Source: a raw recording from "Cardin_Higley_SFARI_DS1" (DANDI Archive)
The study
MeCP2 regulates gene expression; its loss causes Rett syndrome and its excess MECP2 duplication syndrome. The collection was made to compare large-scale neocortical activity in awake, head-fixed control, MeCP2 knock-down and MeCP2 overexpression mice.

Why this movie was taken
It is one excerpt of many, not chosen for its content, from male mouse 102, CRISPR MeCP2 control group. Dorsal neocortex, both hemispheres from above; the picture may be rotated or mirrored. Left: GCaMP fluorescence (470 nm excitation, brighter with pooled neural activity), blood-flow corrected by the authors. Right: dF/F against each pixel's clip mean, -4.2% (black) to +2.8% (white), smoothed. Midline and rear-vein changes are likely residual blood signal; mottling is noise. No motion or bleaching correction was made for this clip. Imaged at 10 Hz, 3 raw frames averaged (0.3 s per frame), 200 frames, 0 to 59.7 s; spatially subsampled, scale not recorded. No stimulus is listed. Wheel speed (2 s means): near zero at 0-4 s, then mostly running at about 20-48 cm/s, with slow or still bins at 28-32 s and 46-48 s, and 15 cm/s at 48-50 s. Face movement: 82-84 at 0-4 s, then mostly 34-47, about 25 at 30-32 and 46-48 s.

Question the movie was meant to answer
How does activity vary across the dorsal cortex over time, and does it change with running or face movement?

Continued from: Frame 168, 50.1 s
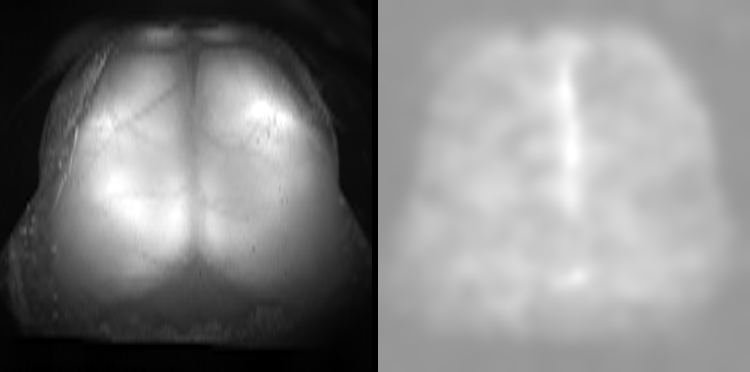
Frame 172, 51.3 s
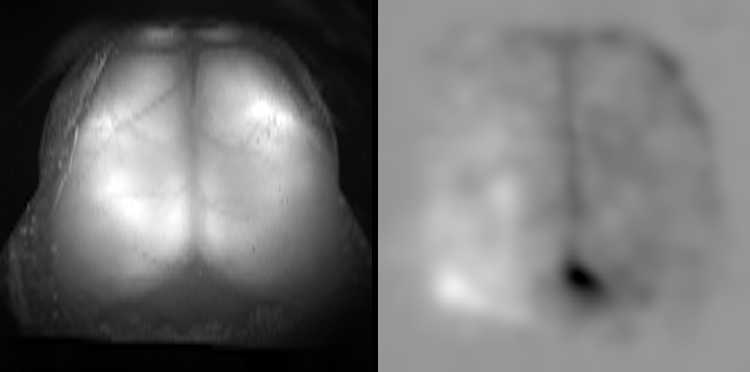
Posterior cortex of one hemisphere rises while the other hemisphere and the veins briefly fall. At 51.0 s posterior cortex is about 1.5% above average on one side and 0.9% on the other, with the confluence and posterior margin bright and the anterior border dark. By 51.3 s the confluence is at the dark end of the scale and the sinus is dark. One hemisphere has dropped to about 0.6% below average with a dark lateral border, while the other's posterior and probable parietal cortex stays about 0.9% high.

Opposing brain edges changing in opposite directions could suggest tilt, but the surface vessels do not slide in the raw fluorescence, so movement within the image plane is not the cause; an out-of-plane tilt cannot be excluded. The persistence of the posterior and parietal signal across both frames, against a vein that reverses completely, favours neural activity on that side, perhaps visual or parietal drive that callosal fibres share only weakly. The dark border and sinus suggest that blood deepens the drop on the other side.

Before this, both hemispheres stay broadly high at 50.4 s, although the sinus remains bright and only the confluence has largely faded, then ease toward average by 50.7 s. Shared arousal-related excitation is therefore plausible, but venous signal can still account for part of the 50.1 s rise.

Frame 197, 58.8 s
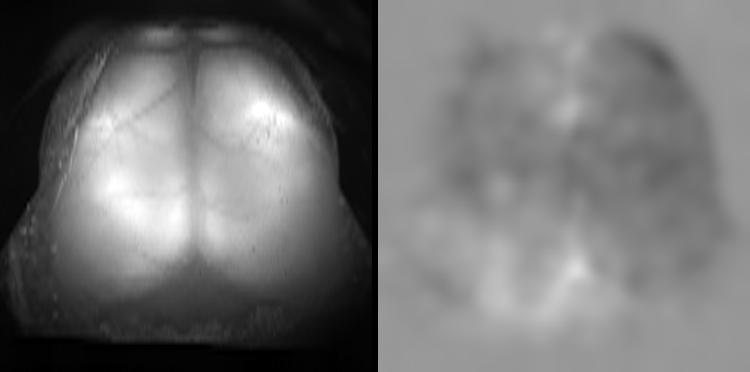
During continued running, a posterior burst ends the hemispheric split and the cortex then drifts through shallow shared lows and highs, without the paired medial deficit seen in both pauses. By 51.6 s both hemispheres are above average again, and at 51.9 to 52.2 s posterior cortex, probably visual, reaches about 2.0% on one side and 1.2% on the other. The confluence is bright too, so blood may add, but the burst spreads well beyond it and is strongest in the hemisphere whose posterior cortex had stayed raised at 51.3 s.

Cortex falls below average by 52.8 s as the confluence darkens. It is low at 53.7 s and lowest at 55.5 s, about 1%, mostly laterally and anteriorly, while medial posterior cortex stays nearer average. Less shared arousal drive could quiet neurons this way, and the absence of a selective fall in the probable limb areas modestly supports linking that pattern to stopping. Both hemispheres are slightly high at 56.4 to 57.0 s. At 56.4 s the anterior sinus is bright and the confluence dark, so the veins do not change as one compartment.

A further shared low reaches about -1.1% at 58.2 s. At 58.8 s the posterior cortex of one hemisphere rises to about 0.5% while the other hemisphere stays low with a dark anterolateral border. This partly repeats 51.3 s, although now the confluence is bright, so one venous state does not explain both splits. The probable parietal spot is only faintly visible.

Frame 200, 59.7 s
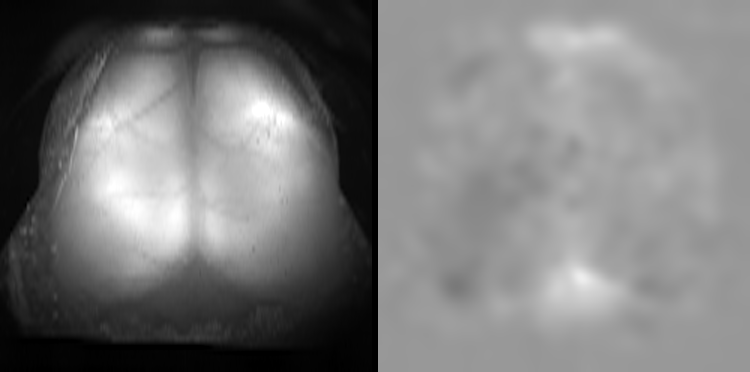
The hemispheric split resolves within 0.6 s as a venous surge runs along the midline, while the mouse probably keeps running. The low hemisphere climbs partway by 59.1 s and reaches about 0.3% above its clip average by 59.4 s, level with the other, whose posterior rise persists to 59.4 s and fades by 59.7 s. Renewed excitation on the quieter side could do this, helped by blood draining from its vessels; nothing in the raw fluorescence shows the brain sliding.

At 59.4 s the confluence saturates and the whole sinus and anterior border brighten, yet most cortex stays near average, and only medial tissue next to the confluence is about 1% high. Venous signal can therefore surge without a matching cortical rise, and the veins sometimes do change together, unlike at 56.4 s. By 59.7 s the sinus has faded, while the confluence and anterior border recover more slowly.

The probable parietal spot is gone, which leaves its origin unproven. The clip ends with cortex near average during running. Moment to moment, running does not hold activity high, but the still bins were the lowest of the clip on average, and the probable limb areas fell most selectively in them; these are the clearest behavioural links.

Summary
Neurons across the dorsal cortex share thalamic, callosal and neuromodulatory drive, and GCaMP reports their pooled calcium. In this control mouse both hemispheres mostly rose and fell together within about a second, with regional differences superimposed. The cortex was low whenever the mouse stood still (0.0-3.6, 29.4-31.2, 46.8-48.3 s), down to about -2.5%, with one brief return near average at 2.1 s led by anterolateral, probably orofacial or somatomotor, patches. Each still period also showed a selective deficit in paired medial patches, probably limb sensorimotor cortex. Posterior cortex, probably visual and retrosplenial, burst at the first running onset (4.2-5.7 s), and medial posterior cortex rose again at 32.7-33.0 s. In both later pauses a posterolateral rise (28.8, 46.2 s) preceded the broad low. During running, shared highs (24.0, 38.7-39.3, 41.4, 50.1 s) alternated with brief lows (9.6, 12.6, 55.5, 58.2 s). The sinus and rear confluence were dark in the pauses and mostly bright during running, and they also swung quickly within running, probably through venous blood volume or pressure. The vessel pattern did not visibly slide.

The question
Yes: activity varies, and it changes with running, though blood limits how much can be called neural. Over the 2 s bins the five still or near-still bins averaged about -1.2% and running bins about +0.2%, with no overlap (correlation with wheel speed about 0.73). Within running bins speed predicted little (about 0.23), so the effect looks like a step between still and running, not a graded one. Brief lows during running are real but average out. Face movement alone does not explain the level: it was highest at 0-4 s, when cortex was low, and lowest in the other pauses, when cortex was also low. Only the anterolateral burst at 2.1-2.7 s suits strong facial motion, and a weak, one-sided anterolateral signal at 47.7 s came with little. The caveat is that the confluence follows running even more closely (about 0.85), the sinus tracks cortex frame by frame (about 0.89), and the broad cortex-running link does not survive allowing for both. Two-second averages leave order uncertain, and one control cannot test MeCP2.

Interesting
First, the paired medial patches fall more than the rest of the cortex in all three still periods and stand out upward at 10.8 s during running. Another recording of the same mouse shows a similar medial deficit when it stops. Limb cortex may lose motor drive or feedback; in other mice steady walking raises somatosensory areas most relative to rest (PMC10120783). I am moderately confident, since medial blood could add. Atlas registration, many stops, and passive versus voluntary limb movement would test this.

Second, posterolateral cortex, probably visual, brightens near both slowings (28.8, 46.2 s), while the veins darken, and does so at the stop in the same mouse's other recording. This could signal a change in self-motion or arousal. My confidence is low to moderate, because posterior bursts also occur in mid-run (15.0, 51.9 s). Frame-rate wheel and pupil traces, with running in darkness, would help.

Third, the large veins act as a second readout of locomotion. In other mice, starting to move quickly lowers haemoglobin in large midline and meningeal veins (PMC11931294), and activity-independent GFP rises about 1% in visual cortex at locomotion onset (PMC12119086), so part of the still-to-running step here may be optical. The confluence can still surge while most cortex stays near average (13.2, 59.4 s). I am fairly confident this signal is non-neuronal. Reflectance imaging and GFP-only control mice could separate the causes.

